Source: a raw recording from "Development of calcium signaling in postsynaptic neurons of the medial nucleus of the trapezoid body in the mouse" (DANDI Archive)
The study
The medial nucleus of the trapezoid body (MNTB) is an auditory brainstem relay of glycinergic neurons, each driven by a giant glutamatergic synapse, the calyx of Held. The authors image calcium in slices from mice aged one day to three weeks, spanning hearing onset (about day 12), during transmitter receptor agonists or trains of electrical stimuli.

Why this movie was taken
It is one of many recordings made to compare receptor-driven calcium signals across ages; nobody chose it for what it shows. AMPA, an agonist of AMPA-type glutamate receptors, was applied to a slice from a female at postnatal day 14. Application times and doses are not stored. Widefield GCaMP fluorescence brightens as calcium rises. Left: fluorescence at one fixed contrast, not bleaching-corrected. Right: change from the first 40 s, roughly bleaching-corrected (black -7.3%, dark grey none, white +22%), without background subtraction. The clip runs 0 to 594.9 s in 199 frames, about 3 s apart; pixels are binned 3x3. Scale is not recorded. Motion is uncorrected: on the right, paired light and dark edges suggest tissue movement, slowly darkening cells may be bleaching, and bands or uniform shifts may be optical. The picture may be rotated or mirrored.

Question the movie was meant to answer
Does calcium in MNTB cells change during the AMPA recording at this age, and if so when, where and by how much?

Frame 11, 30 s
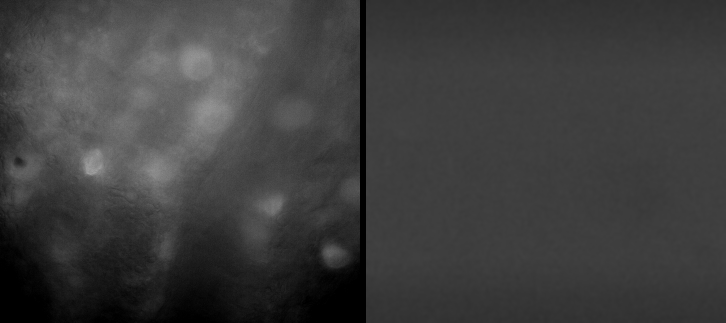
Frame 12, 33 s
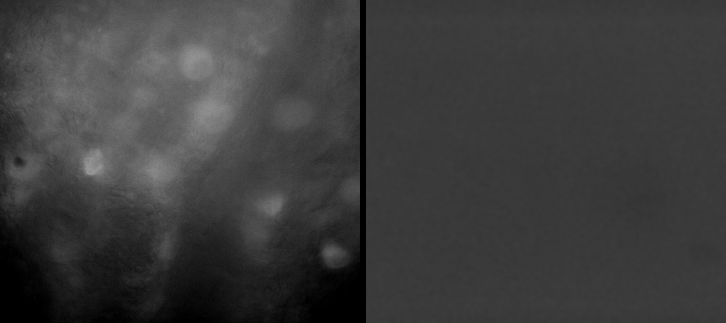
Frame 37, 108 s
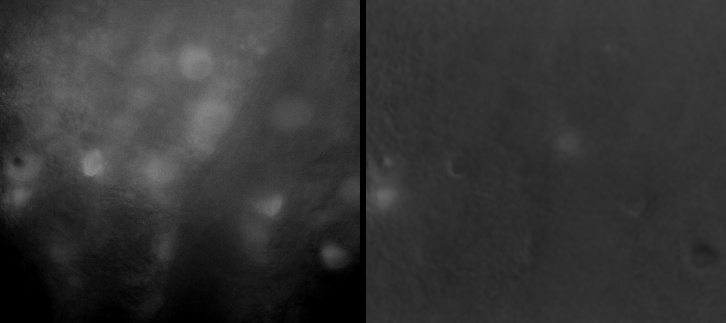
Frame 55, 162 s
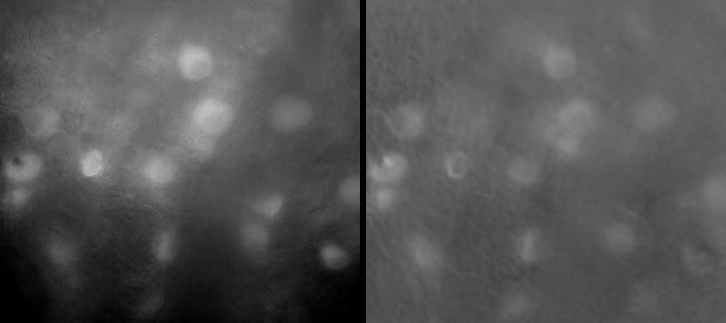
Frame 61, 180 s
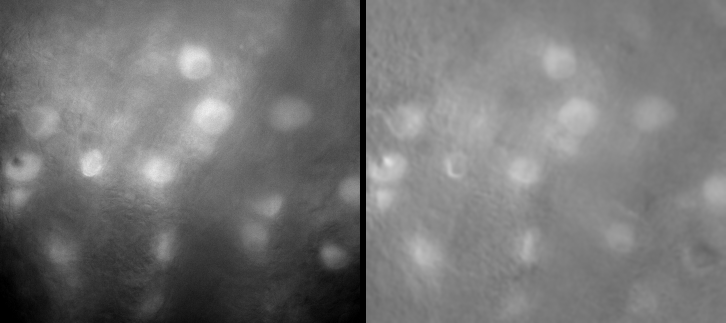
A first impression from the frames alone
One soma fires a separate slow calcium transient about 40-50 s before the population response, then responds again. Seen: the cell is nearly flat at 84 s, strongly raised at 99-108 s, much weaker at 117 s and almost gone by 135 s. It then rises again with many other somata at 150-180 s. No other soma shows this complete rise and fall before the main onset. Drift is unlikely because the whole soft-edged profile brightens without a paired dark edge. Inference: this could be spontaneous activity, a burst from its own calyx or inputs, an astrocyte transient, or the first superficial cell reached by agonist that then recovers. Falling back while the agonist would still be arriving argues against simple early AMPA access. A two-phase response in one cell suggests the trigger differs from that of the population wave.

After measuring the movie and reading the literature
One relay neuron's calcium rises before the rest
In a brain slice from a two-week-old mouse, one sound-relay cell showed its own half-minute calcium rise and fall about a minute before its neighbours responded to the drug, then responded again with them; drug timing was not logged, so the trigger is unknown.

No drug time, drug-free recording, TTX or cell marker is available, so the cause of this event is untested.

What is seen is solid. One soma at the field edge, 1 of 17 responding peaks mapped, rises from about 88 s, peaks at 105 s almost 5% above its surroundings, and falls to a quarter of that by 138 s. It re-rises with the population at 141-157 s and reaches the same local height. Drift is about 0.15 pixel, the raw fluorescence shows it, and the change is one round body with no dark partner. Every raw frame is kept, so projection or averaging did not create it. Widefield light leaves open that a second cell at another depth contributes.

It is not the only early event. The dark-centred neighbour has a small one at 75 s; another cell ramps from 84 s but peaks only as the population starts. In the NMDA movie from the same animal, four sites brighten at 33-57 s. One AMPA movie from another animal has one cell at 72 s. A second has two, but its field is already brightening and moving, so I call it ambiguous. Two movies gave none. Altogether 9 early sites in 4 of 6 movies; 7 fell to half by about 120 s; only 3 clearly responded again, all in one animal.

Was drug present? I infer a solution switch near 2 min from recurring image jolts, so the rise and peak would precede drug, though not the whole fall. The inference is weak: the matching jolt near 240 s is not significant alone, two movies have jolts at other times, and two cross +1% field brightness by 90-96 s. For a pre-drug event: recovery before the population rises, no spatial front, and the very early events under NMDA. Against steady spontaneous activity: no comparable event in the main movie at 300-560 s. Early clustering suggests a response to light, handling or slicing, and the NMDA events begin near a brightness dip at 33 s.

I put a pre-drug isolated transient at 65% and early agonist access at 25%. The nearest paper I opened describes injured, calcium-loaded cortical neurons, none of 39 of which responded to stimulation; this cell recovers and responds. The parts of the source paper I read do not mention such events. Sporadic calcium events in slices are a familiar kind of thing. The useful point is modest: the baseline in these recordings is not always quiet, and a drug-free run with and without TTX would decide the rest.

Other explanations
Alternatives to a pre-drug event:
1. Early or leaking agonist reaching one cell, then recovery: about 25%. For: cells A and B both precede the rest; drug times are not logged; some movies brighten by 90-96 s. Against: A falls before the population rises; onset times show no spatial front (plane fit r2 0.10); NMDA-movie events occur at 33-57 s.
2. Motion, focus or illumination artefact: under 3% for A.
3. Two overlapping cells at different depths, one giving each phase: about 7%. Peak positions agree within about 2-3 px, but widefield light cannot exclude it.
Possible triggers if pre-drug (none tested):
- Slice injury or response to the start of blue light or to handling. For: events cluster in the first 110 s, and the NMDA-movie events start near a brightness dip at 33 s. Against: A, and two NMDA-movie cells, respond again, unlike calcium-loaded injured cells in PMC11232372.
- Local synaptic, astrocytic or spike-driven excitation.
- Carry-over from an earlier agonist run; the paper lets a slice be used once per agonist.
- Astrocyte rather than neuron: unlikely given GlyT2-Cre expression, but no marker.

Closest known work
Nearest opened: PMC11232372 (passages). Same: abnormal calcium in neurons of acute slices. Differs: cortex, tonic calcium loading, and none of 39 loaded neurons responded to NMDA puffs or 4-AP activity; cell A recovers and responds. Left as new: a recoverable isolated transient followed by an agonist response in P14 MNTB, seen at 3 sites in one animal.
PMC13679670 (opened in part): same data and drug; reports the sustained AMPA response, with no early single-cell event found in the text read.
Search abstracts only, not opened: PMC5285330 (astrocyte-dependent slow inward currents in pedunculopontine neurons; different nucleus, electrical recording); PMC13197447 (non-calyceal inputs to MNTB with asynchronous release; evoked); PMC8871368 (cochlea-driven bursts in MNTB before hearing; a slice has no cochlea).
Searches covered open titles and abstracts only, so absence is weak evidence.

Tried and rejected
- Drift or focus: rejected for A.
- Could the processing create it? The main movie keeps every raw frame 2-200 with no projection or time averaging. Pixel binning, 1.5 px smoothing and linear bleaching correction cannot make a local 30 s event, and the uncorrected left panel shows it. In the NMDA movie the events at 33-39 s overlap the 40 s baseline window, which biases their size but not their shape.
- Travelling agonist front: not seen.
- Uniqueness of the cell: rejected.
- The automatic detector ranks A first in the main pre-switch window, but in drifting movies many hits are motion edges and were discarded by difference image. Selection of the sites counted was therefore partly by eye.
- Apparent transients at 114 and 240 s in rec_16244294 are whole-slice jolts.
- One script failed and was rerun.
- My first draft called the repeats 3 of 5 and the pre-drug reading 75%; the early field brightening in rec_16244263 and the lack of late events made me lower both.

